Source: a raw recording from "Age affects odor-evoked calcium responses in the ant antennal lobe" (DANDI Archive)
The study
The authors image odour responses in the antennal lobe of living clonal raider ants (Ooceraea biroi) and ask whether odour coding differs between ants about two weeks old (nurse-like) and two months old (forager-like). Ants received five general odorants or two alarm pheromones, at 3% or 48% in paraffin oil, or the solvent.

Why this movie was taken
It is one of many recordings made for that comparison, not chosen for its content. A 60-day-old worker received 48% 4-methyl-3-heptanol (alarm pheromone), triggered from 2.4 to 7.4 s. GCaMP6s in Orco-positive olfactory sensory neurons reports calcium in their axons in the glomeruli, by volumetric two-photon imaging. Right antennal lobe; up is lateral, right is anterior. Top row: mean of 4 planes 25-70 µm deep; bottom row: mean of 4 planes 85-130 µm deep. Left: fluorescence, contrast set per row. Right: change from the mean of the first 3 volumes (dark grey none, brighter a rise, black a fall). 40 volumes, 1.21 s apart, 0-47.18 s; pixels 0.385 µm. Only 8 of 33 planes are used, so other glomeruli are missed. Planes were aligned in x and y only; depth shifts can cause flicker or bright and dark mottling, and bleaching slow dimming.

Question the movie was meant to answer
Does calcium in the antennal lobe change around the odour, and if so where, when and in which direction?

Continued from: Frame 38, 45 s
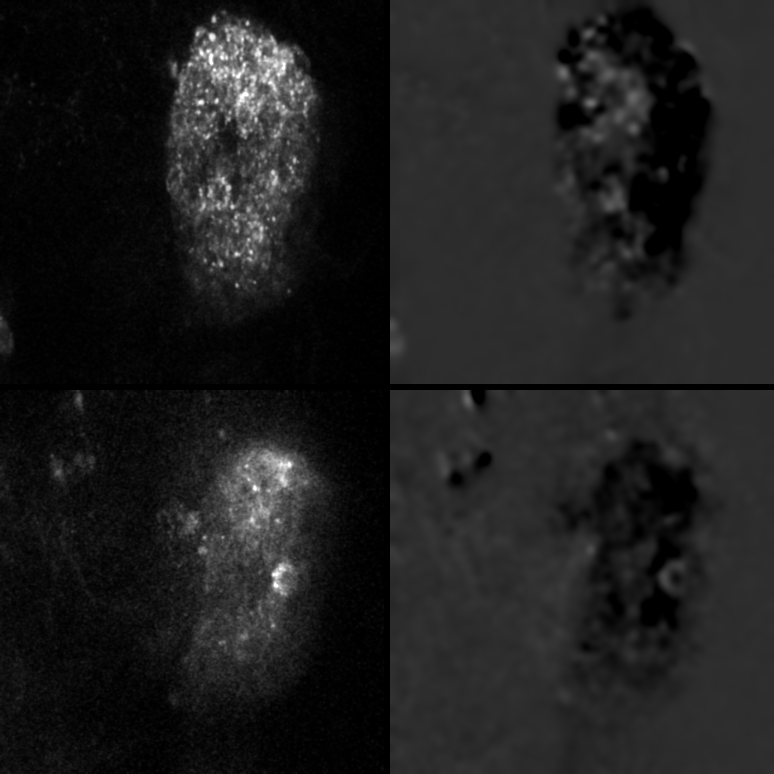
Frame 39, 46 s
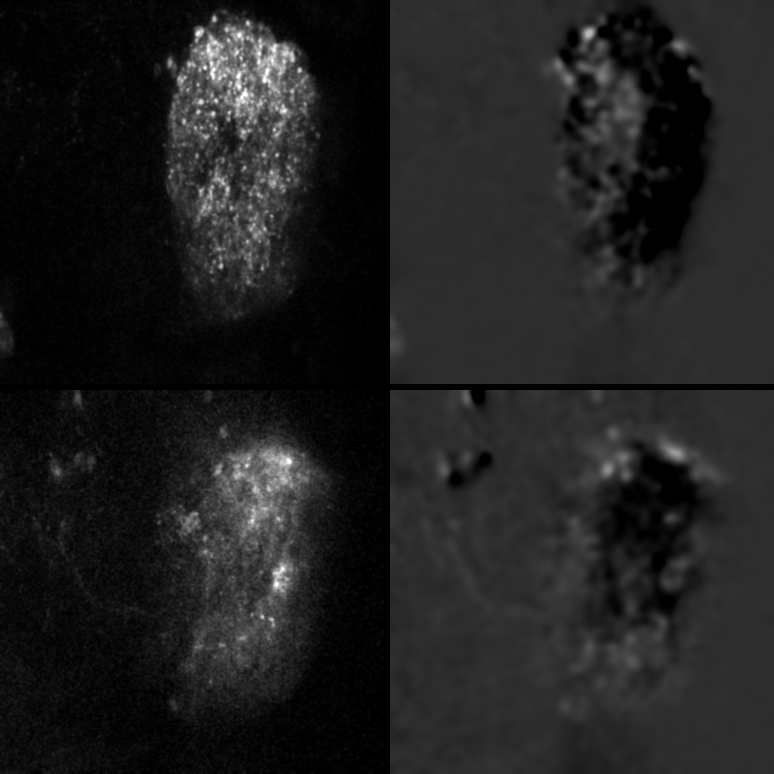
The antennal lobe moves back after the brief displacement at 45 s, and the sensory axons show no new odour response. In the deeper neuropil, the lateral rim, the medial end and the posterior cluster recover within one volume, and the thin process posterior to the lobe, clear at 42-44 s but faint at 45 s, is distinct again. A labelled process cannot return through calcium alone while so many separate structures change together, so the planes have probably returned to nearly their 44 s depth. Shallow puncta rearrange with the return.

The candidate glomerulus keeps its place and remains bright in the fluorescence, while its crescent becomes a faint, more filled patch. Its axons have the same brightness as at 44 s, slightly below their pre-odour level, so its calcium has probably fallen far from the peak and the crescent at 45 s reflected the displaced cut. The anterior-medial tip also recovers only to about its pre-odour level or below. The shallow strip lateral to the core persists weakly.

Overall, one deep glomerulus probably responded to the pheromone from about 6 s, and a second at the anterior-medial tip probably did so from about 8-10 s; broad decreases elsewhere do not establish inhibition.

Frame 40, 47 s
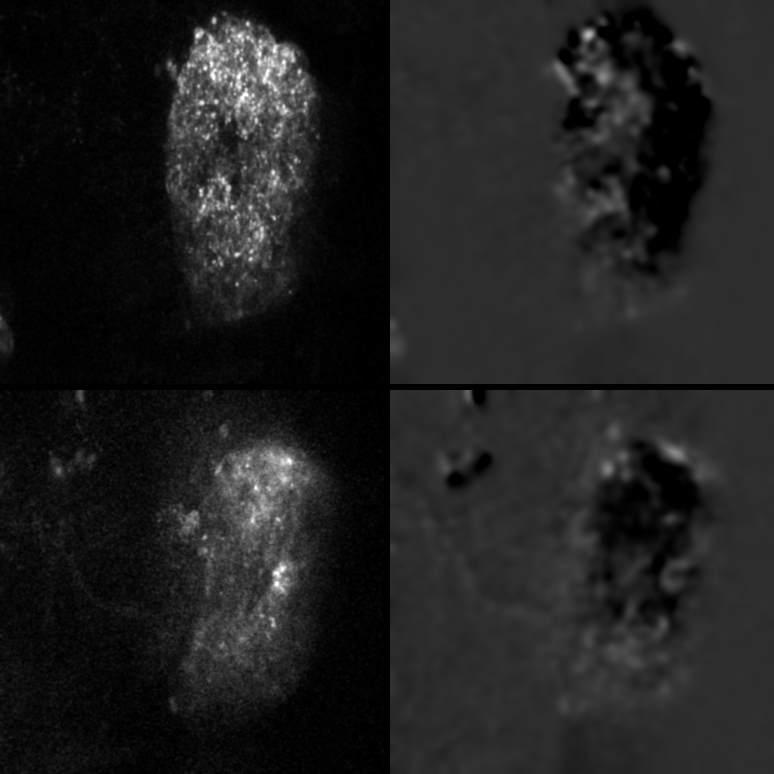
The lobe stays close to the position it regained at 46 s, and the sensory axons end the recording without a new odour response. In the shallower neuropil, puncta shift slightly and group into arcs around darker centres, especially medially, as the planes probably cut glomerular shells at a slightly different depth. Deeper, the lateral rim and the process posterior to the lobe barely change.

The candidate glomerulus shows a faint crescent around a dark centre and remains the brightest deep spot, but its axons are no brighter than a volume earlier and sit about 3% below their pre-odour level. The crescent therefore fits sampling better than renewed firing almost 40 s after odour shutoff. Because the rest of the deep neuropil has dimmed by nearly a fifth, probably through bleaching and drift, a small remaining calcium rise cannot be excluded, and whether this glomerulus has fully returned to rest stays unresolved.

The anterior-medial tip is back at its pre-odour level. The shallow strip lateral to the core dims a little further, and the anterior fall continues unchanged. The early, deep mid-lobe glomerulus is the most credible pheromone response in these planes, with the anterior-medial tip a probable second.

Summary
Orco-positive olfactory sensory neurons carry odour signals from the antenna to antennal-lobe glomeruli. In insects generally, axons sharing a receptor type converge there and contact projection neurons and local interneurons. At rest, labelled terminals fill the lobe around a sensor-poor shallow core, and no glomerulus switches on before the odour. A brief displacement at 2 s alters many structures together, then largely reverses by 4 s. From about 6 s, late in the odour, axons in one spot about 10 µm across on the deep anterior side, midway along the lobe, brighten. They stay up after odour shutoff, peak about 30% above their pre-odour level at 18-19 s, and return to that level by 40-42 s. A second spot at the deep anterior-medial tip starts near 8 s, reaches nearly 40% at 10-17 s and is back by 39 s. Meanwhile the whole lobe dims by about a fifth, most on the shallow anterior side and in the deep lateral neuropil, probably through bleaching and depth drift. A brief displacement at 45 s reverses at 46 s.

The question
Yes, in part. Axonal calcium probably rises in one deep, anterior, mid-lobe glomerulus: no response at 4-5 s, faint near 6 s, clear at 7-8 s, strong at 21 s, nearly gone by 39 s. Its compactness, fixed place and onset before the 7 s shift favour a real response. A second trial of the same odour in this ant shows a rise at a similar place from about 8 s, again outlasting the odour. A second rise at the anterior-medial tip is probable but less certain: it lies at the lobe's edge and did not stand out in that repeat, although two other ants given this odour brighten near the medial end. The late size of the main response is uncertain because the lobe dims and shifts in depth. Falls elsewhere do not establish inhibition. The posterior cluster remains ambiguous, since it exceeds its pre-odour brightness at 4-6 s but is also cut differently. One trial cannot show age effects, the solvent's effect, or responses in unseen planes.

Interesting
1. The candidate glomerulus stays raised for about 30 s after shutoff. Retained pheromone or prolonged receptor firing could keep an alarm signal active. I am fairly sure of persistence to about 36 s, and the repeat trial supports it. In this same ant, isopropanol also raised a spot at a similar place, which decayed slowly too, so neither the place nor the slow decay need be specific to alarm pheromone. Measured odour clearance, lower doses, solvent trials and glomeruli matched between recordings would test this.

2. Its rise repeatedly appears as a ring or crescent, suggesting sensory axons end mainly in an outer shell, as in hornets, where they penetrate the glomerulus's outer rim (PMC5469875). Confidence is moderate, since the cut varies. High-resolution stacks with co-labelled projection neurons would test it.

3. A shallow strip just lateral to the core brightens by about 50% within 2.4 s at 25-27 s, almost 20 s after the odour, and fades only slowly. Nothing else steps with it, so a sustained local calcium rise is likelier than drift, but a link to the pheromone is doubtful. Repeated pheromone, solvent and no-odour trials with three-dimensional motion correction would separate these.

